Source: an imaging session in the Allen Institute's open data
# A still image changes hands in visual cortex, and leaves its negative behind

A pattern that stays motionless on a screen might be expected to fade from the visual cortex. In this mouse it did not. Each new striped pattern set off a burst in one group of neurons. As the burst died away, a second group, lying mostly deeper, climbed for several seconds and stayed active until the pattern was removed. The cortex then carried a faint reversed copy of the old pattern for ten seconds or more, as though black and white had been exchanged.

The mouse, a beginner at its task, reported only 15% of the pattern changes. Yet its cortex registered essentially all of them, and most made its legs falter. It rarely answered unless it had recently had water.

## The circuit and the experiment

Primary visual cortex receives signals from the retina by way of the thalamus. They arrive mainly in layer 4 and pass up to layers 2 and 3. Many neurons here prefer edges of one orientation. Some also require the light and dark sides of the edge to fall in particular places.

The recording follows 2,871 neurons for an hour in a three-month-old female mouse. They lay in eight planes, 40 to 319 µm deep, under a patch of cortex 400 µm wide. Excitatory and inhibitory neurons alike carried the calcium indicator jGCaMP8s, concentrated in their cell bodies, and the two kinds cannot be told apart here. Each cell was imaged about 9.5 times a second. Activity is given as the percentage rise in fluorescence above baseline (ΔF/F).

The mouse was at the first stage of the Allen Institute's change-detection task in which water must be earned (Groblewski et al., 2020). A stationary black-and-white grating filled the screen and from time to time switched between vertical and horizontal. A lick within one second earned water, and a premature lick postponed the change. Ten misses in a row brought a free drop. Each orientation came in two versions, which by the task's design have their black and white stripes exchanged. I call each the other's negative.

There were 340 changes, with no blank between gratings, and a grating stayed for a median of 8.5 s. Later training stages flash images for only a quarter of a second. The mouse was head-fixed on a disc and ran for 93% of the hour, typically at 31 cm/s. All measurements below come from this one session.

## 1. Transient cells hand the image over to slow cells

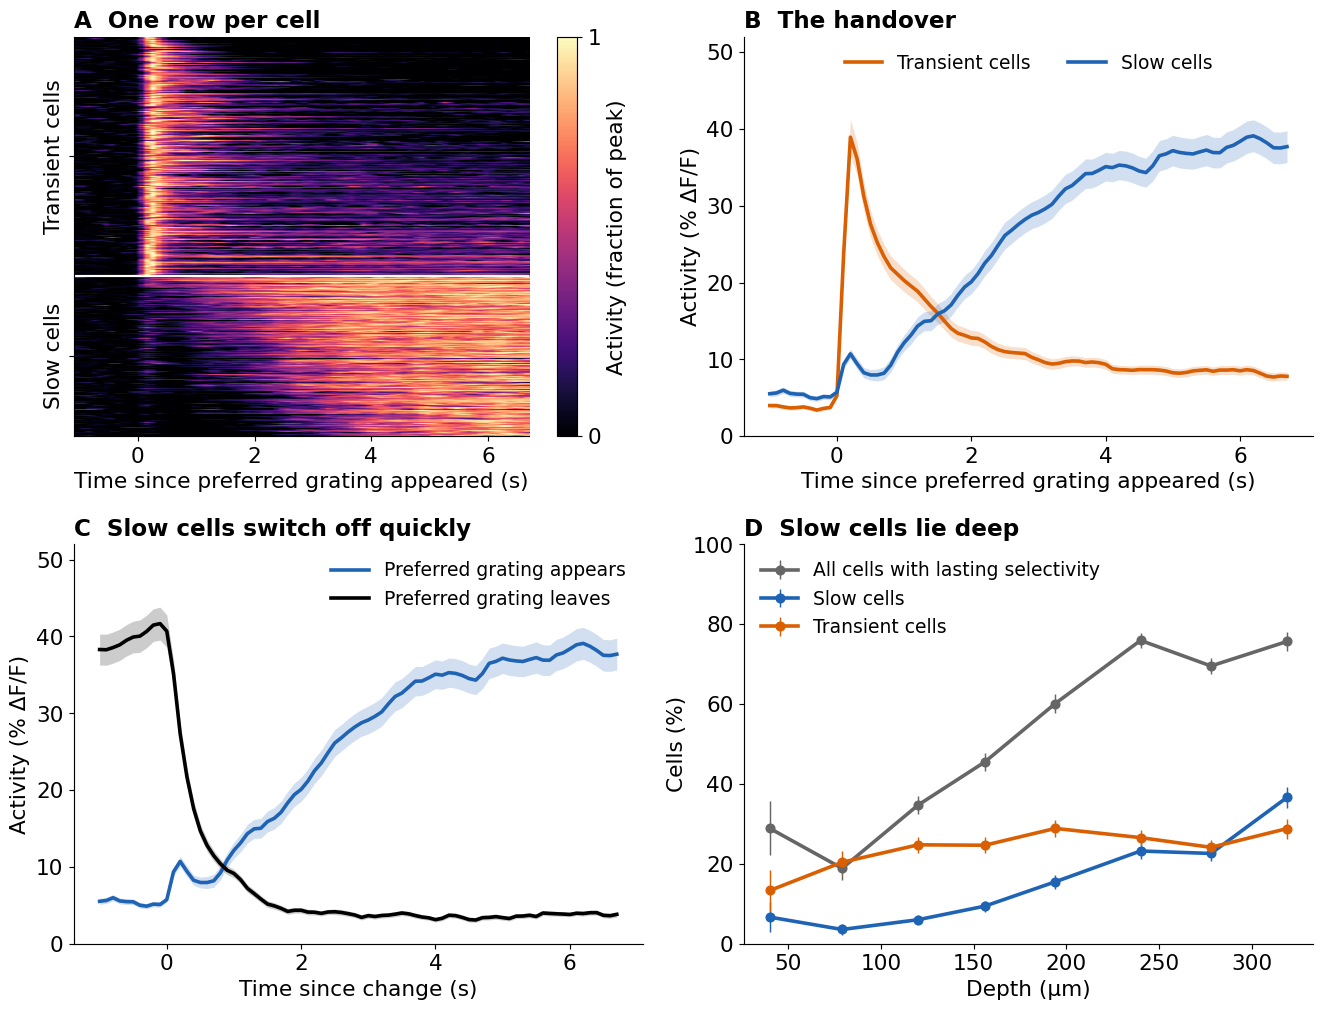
*Responses to each cell's preferred grating. Panels A to C show the clearest cells, on trials not used to pick them. Bands and bars are standard errors.*

Averaged over all neurons, the response looked simple. It began within about 50 ms of the change, peaked by 0.2 s and was gone by 1.5 s. The flat average that followed concealed two opposite movements.

About a quarter of the neurons (733) were transient cells, which responded at the change and then declined. For their preferred grating the clearest jumped from 4% to 39% ΔF/F and sank back to 8%. Another 17% (494) were slow cells, which were selective for a grating and more active after four seconds than at its arrival. They typically gave only a small twitch at the change, and then climbed from about 5% to 37%. The typical slow cell needed 2.4 s to get halfway. On long presentations they were still at their plateau after 15 s.

These groups are probably the ends of a continuum, and a looser criterion makes a quarter of neurons slow. At least 57% had lasting selectivity, meaning that they favoured one grating four to seven seconds after it appeared. Cells with both an onset response and lasting selectivity kept the same favourite in 68% of cases. The early and late population patterns correlated at only 0.2, or about 0.5 once activity left over from the previous grating was subtracted. Each correlated with its own repeats at 0.85 or more.

A sluggish indicator cannot account for the whole climb, because the same cells lost half their signal within 0.3 s when their grating left. Calcium build-up may still exaggerate it: estimated firing got halfway in about 1.2 s, and by that noisier measure roughly half as many neurons qualified as slow. The climb was almost absent from the surrounding tissue. It occurred without licking, in both halves of the hour, and whether or not the mouse broke its stride.

Other work offers a mechanism. During ten-second drifting gratings, some pyramidal cells in mouse visual cortex weaken while about as many strengthen, according to the balance of input from parvalbumin and somatostatin interneurons (Heintz et al., 2022). My guess is that the change recruits inhibition that holds the slow cells down, and that they emerge as it wanes. But inhibition was not measured, and larger bursts were not followed by slower climbs.

## 2. The lasting image is held mainly by deeper cells

Transient cells were spread fairly evenly. They made up 24% of neurons at 79 to 156 µm and 26% at 240 to 319 µm. Over the same ranges, slow cells rose from 7% to 26%, and they reached 37% in the deepest plane. Lasting selectivity of any kind doubled, from 36% to 73%.

The gradient held among cells with equal measurement noise. Deeper cells were more active overall, which explains part of it. Among the cells with the strongest signals, slow cells were still twice as common at depth (40% against 20%).

Unresponsive neurons had the opposite distribution. Only 7% of all cells showed no reliable rise, fall or preference at any time after a change. They made up 26% of the top two planes and 1% of the bottom three. They had weak signals and were also less tied to running and drinking than other cells. Pooled together, these 202 cells still identified the grating on 80% of fresh trials, where chance is 25%. Some must carry faint visual signals, either their own or stray light from neighbours.

The deepest planes probably lie in or near layer 4. A plausible reading is that steady thalamic input keeps cells there active, while the upper layers pass on proportionally more of the change and less of the standing scene. Layers were not confirmed anatomically.

## 3. The lasting code records where the stripes fall

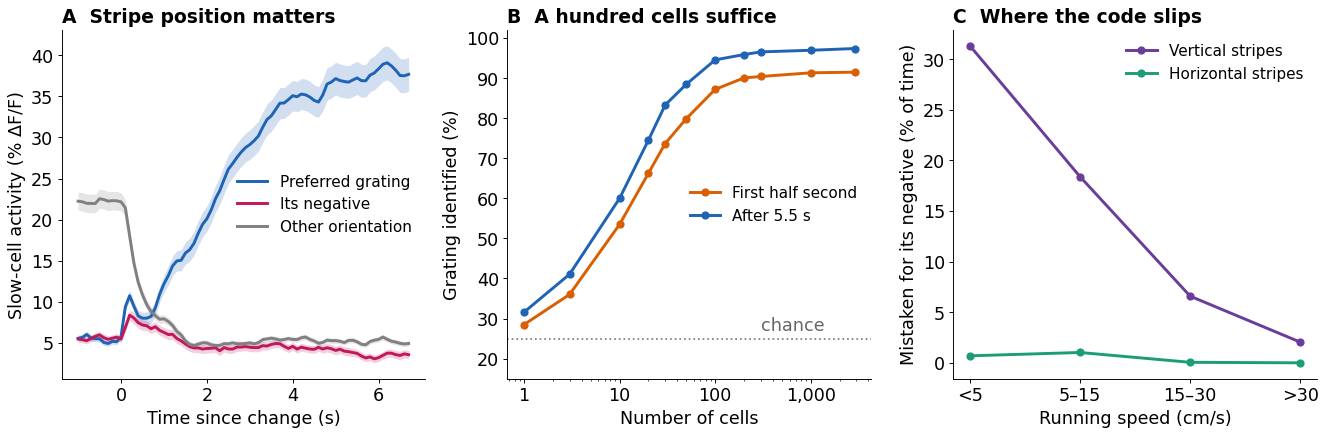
*A: slow cells during each kind of grating. The grey line starts high because the preceding grating was often the preferred one. B: accuracy of a readout from randomly chosen cells. C: its errors once a grating had stood for three seconds.*

The task requires only that orientation be noticed, but slow cells were far more particular. They reached 37% ΔF/F for their preferred grating and just 4% for its negative, no more than the 5% they gave to the other orientation. Of all cells with lasting selectivity, 89% distinguished a grating from its negative. This is the behaviour of classical simple cells, whose receptive fields have separate light-preferring and dark-preferring zones. A steady black stripe over one zone and a white stripe over the other would drive such a cell, and the reverse would silence it.

Few cells were needed to read this code. Given 0.4 s of activity late in a presentation, 10 random cells identified which of the four gratings was showing on 60% of held-out trials. Thirty cells reached 83% and 100 cells reached 95%, or 91% with slow cells excluded. The onset burst gave 87% with 100 cells. From three seconds onward the full population virtually never mistook the orientation, even for gratings that stayed beyond 20 s.

Its errors about stripe position were lopsided. Vertical gratings were mistaken for their negatives 6.5% of the time, and horizontal gratings 0.1%. The vertical errors rose from 2% during fast running to 31% when the mouse was nearly still. About 60% of them fell in the last quarter of the hour, though the link to speed also held earlier.

Eye movements are the likely cause. Head-fixed mice move their eyes mainly sideways (Meyer et al., 2020). A sideways shift slides vertical stripes across a receptive field but leaves horizontal stripes in place. Eye position was not available, so this is an inference. Small eye movements may also help keep the image from fading. When the mouse stood still, slow cells fell from 37% to 21% ΔF/F even for horizontal gratings. That weakening, however, produced almost no errors.

## 4. The departed grating persists as its negative

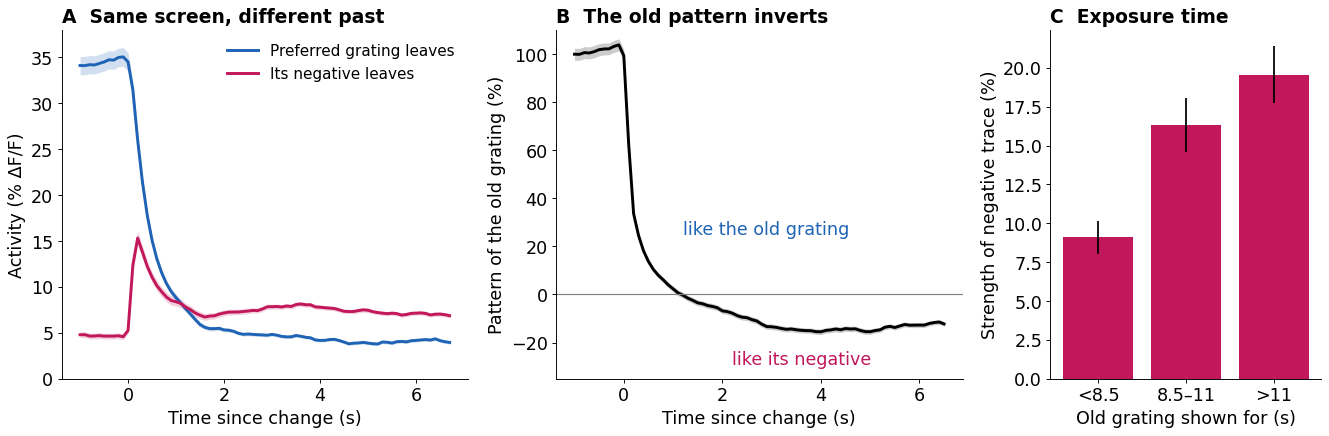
*A: cells with a strong preference for one stripe position, after a switch to the other orientation. B: resemblance of population activity to the old grating rather than its negative, where 100% is the real grating. C: the reversed trace four to seven seconds after the change.*

The same grating evoked different activity depending on what it had replaced. Consider a cell that prefers one vertical grating, while the screen shows horizontal stripes. If the previous image was its favourite, the cell fell quiet. If it was the negative of its favourite, the cell stayed mildly active. Among 834 cells with strong position preferences, activity four to seven seconds later averaged 7.3% ΔF/F after the negative and 4.1% after the favourite. The difference had this sign in 79% of them. They also burst as the negative vanished, but its arrival evoked about 60% as much, so that burst is partly a response to any change.

Across the population, the pattern belonging to the old grating collapsed, crossed zero at about 1.2 s and reversed. At four to seven seconds the reversed pattern had 14% of the strength of a real grating. At 10 to 14 s it still had 7%. Six seconds after a change, the population revealed which of the two possible gratings had come before on 88% of trials, where chance is 50%.

Longer exposure left a stronger trace. It measured 9% after gratings shown for under 8.5 s and 20% after those shown for over 11 s. The dependence held after allowing for licking and time in the session. Leftover calcium would have given the opposite sign, and the trace was equally clear in uncorrected fluorescence. For unknown reasons it was about twice as strong after vertical as after horizontal stripes, and it halved between the first and second halves of the hour, from 18% to 9%.

The onset burst also depended on the past. For 46% of transient cells, the response to their preferred grating differed according to its predecessor. The burst signalled something like the new image minus part of the old one.

These are the properties expected of a negative afterimage. Retinal ganglion cells rebound when a prolonged stimulus ends, although how much cortex adds to human afterimages is debated (Dong et al., 2017). Fatigue could explain the lull in recently active cells. It less easily explains why cells that the old grating had left quiet were more active afterwards the longer it had stood. My guess is adaptation to light and dark earlier in the pathway, though release from inhibition within cortex could look the same. Whether the mouse perceives an afterimage is unknown.

## 5. Missed changes reach both the cortex and the legs

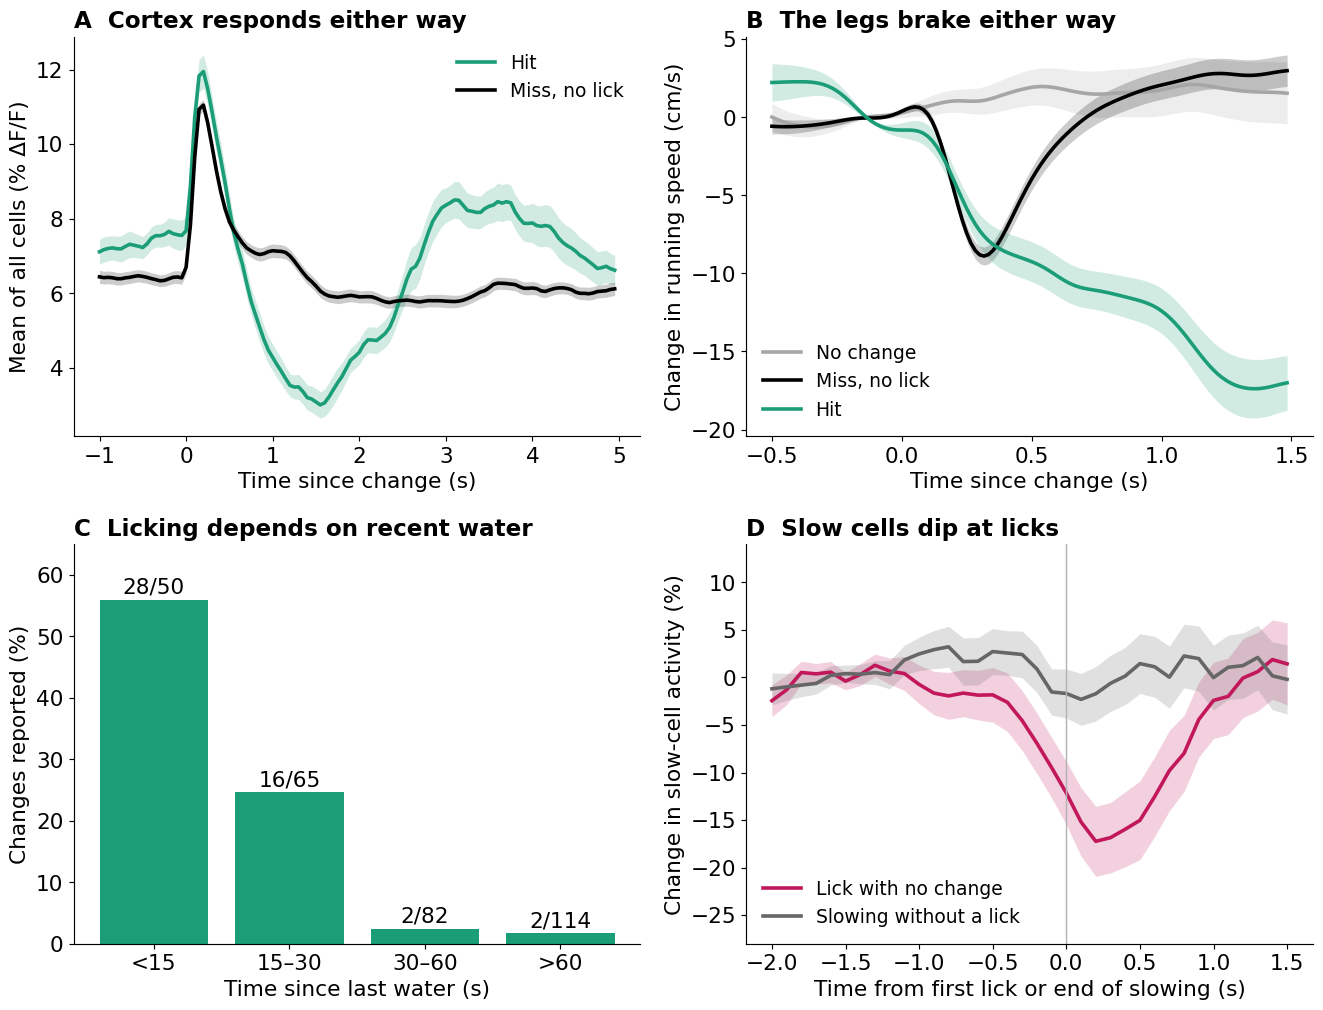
*A, B: neural activity and running around reported and missed changes. C: hit rate against time since water. D: slow cells during their preferred grating, around uncued licks and around slowdowns without licking.*

Leaving aside 29 changes that came with free water, the mouse reported 48 of 311. It licked at only 3 of 58 sham changes, when nothing happened on the screen. Its answers were slow, with a median delay of 0.82 s, and 25 of the misses were followed by a lick in the second after the deadline.

The misses were not failures of the visual response. The transient cells' burst on hits was 0.96 times its size on misses (95% interval 0.88 to 1.05). A readout of the population detected all 263 missed changes and none of the sham changes. One hundred random cells separated change from no change with 94% accuracy.

The mouse's running showed that the signal reached its motor system. About 0.15 s after a change it began to brake. On the 232 misses with no lick at all, it lost 7.3 cm/s from a speed of 32 cm/s, and was back up to speed by 0.7 s. On hits it lost a similar 8.2 cm/s over the same early interval. Speed dropped on 80% of those misses, against 43% of sham changes.

This resembles the innate pause that a flash of light causes in running mice, which is driven partly by layer 5 of visual cortex through the superior colliculus (Liang et al., 2015). The cells recorded here need not be its source. Their burst did not predict the size of the brake once running speed and time in the session were allowed for. The brake also faded to 2.4 cm/s in the last quarter of the hour, while the burst shrank only modestly. It could be a habituating reflex or an early fragment of the learned response.

## 6. Recent water predicts the answer better than the cortex does

Hits came in runs. Within 15 s of its last drop, the mouse reported 56% of changes. At 15 to 30 s it reported 25%, and beyond 30 s only 2%. This was not indiscriminate licking, since sham changes within 15 s of water drew a lick only 2 times in 20. Nor did the brake vary with this state. On misses it was about 7 cm/s whether water had come recently or over a minute ago.

Part of this relation simply reflects an engaged mouse earning more water. But the free drops, delivered only after ten straight misses, were followed by a hit on the next change 7 times in 24, compared with 4% after an ordinary miss. All seven came in roughly the first half hour, and the last twelve drops brought none.

Visual cortex carried some sign of this readiness. Its activity in the two seconds before a change ranked a future hit above a future miss 77% of the time, where chance is 50%. Time since water did better by itself, at 89%, and the neural prediction was weak once reward history and speed were taken into account (a correlation of 0.16). These cells probably echo a motivational state set elsewhere, which decides whether a well-registered change becomes a lick.

## 7. Cortex quietens as the mouse licks

The large difference between hits and misses came after the decision. While the mouse drank, estimated firing across the population was a third lower than at the same moment on unanswered changes. Around reward, 13% of neurons were reliably suppressed and 4% excited. Three seconds after a hit, activity rebounded above its starting level.

Uncued licks showed a similar dip without any water or image change. In the 0.6 s before such a lick, 84 cells reliably decreased their activity and only 15 increased it. There was thus little sign of a build-up to action, or of a false change signal prompting the lick. Slow cells viewing their preferred grating lost 16% of their activity just after the lick began, and recovered in about a second.

Running is a serious rival explanation, because the mouse slowed before it licked and speed was well represented here. A readout of 100 cells tracked speed with a correlation of 0.66. Abrupt slowdowns without licking also lowered average activity, so the early part of the dip cannot be assigned to preparing a lick. But those slowdowns did not suppress the driven slow cells, and the suppression during drinking remained after allowing for speed. Something that accompanies licking therefore seems to turn down the standing image. It could be a motor-related input to cortex or merely a movement of the eye or eyelid. Even unresponsive cells dimmed by 0.7% during drinking, so slight tissue movement may contribute.

## What this says about the circuit

Several seconds into an unchanging view, this patch of cortex was representing three things: the present pattern and the position of its stripes, a reversed trace of the previous pattern, and the animal's own movement. The present pattern was carried most strongly by cells whose first half second gave little hint of their later activity. For this novice mouse, the visual evidence needed for the task was already ample, and what it lacked was a dependable link from that evidence to licking. One session cannot show whether the slow cells are a distinct cell type, or whether they would be as prominent in a mouse that ran less.

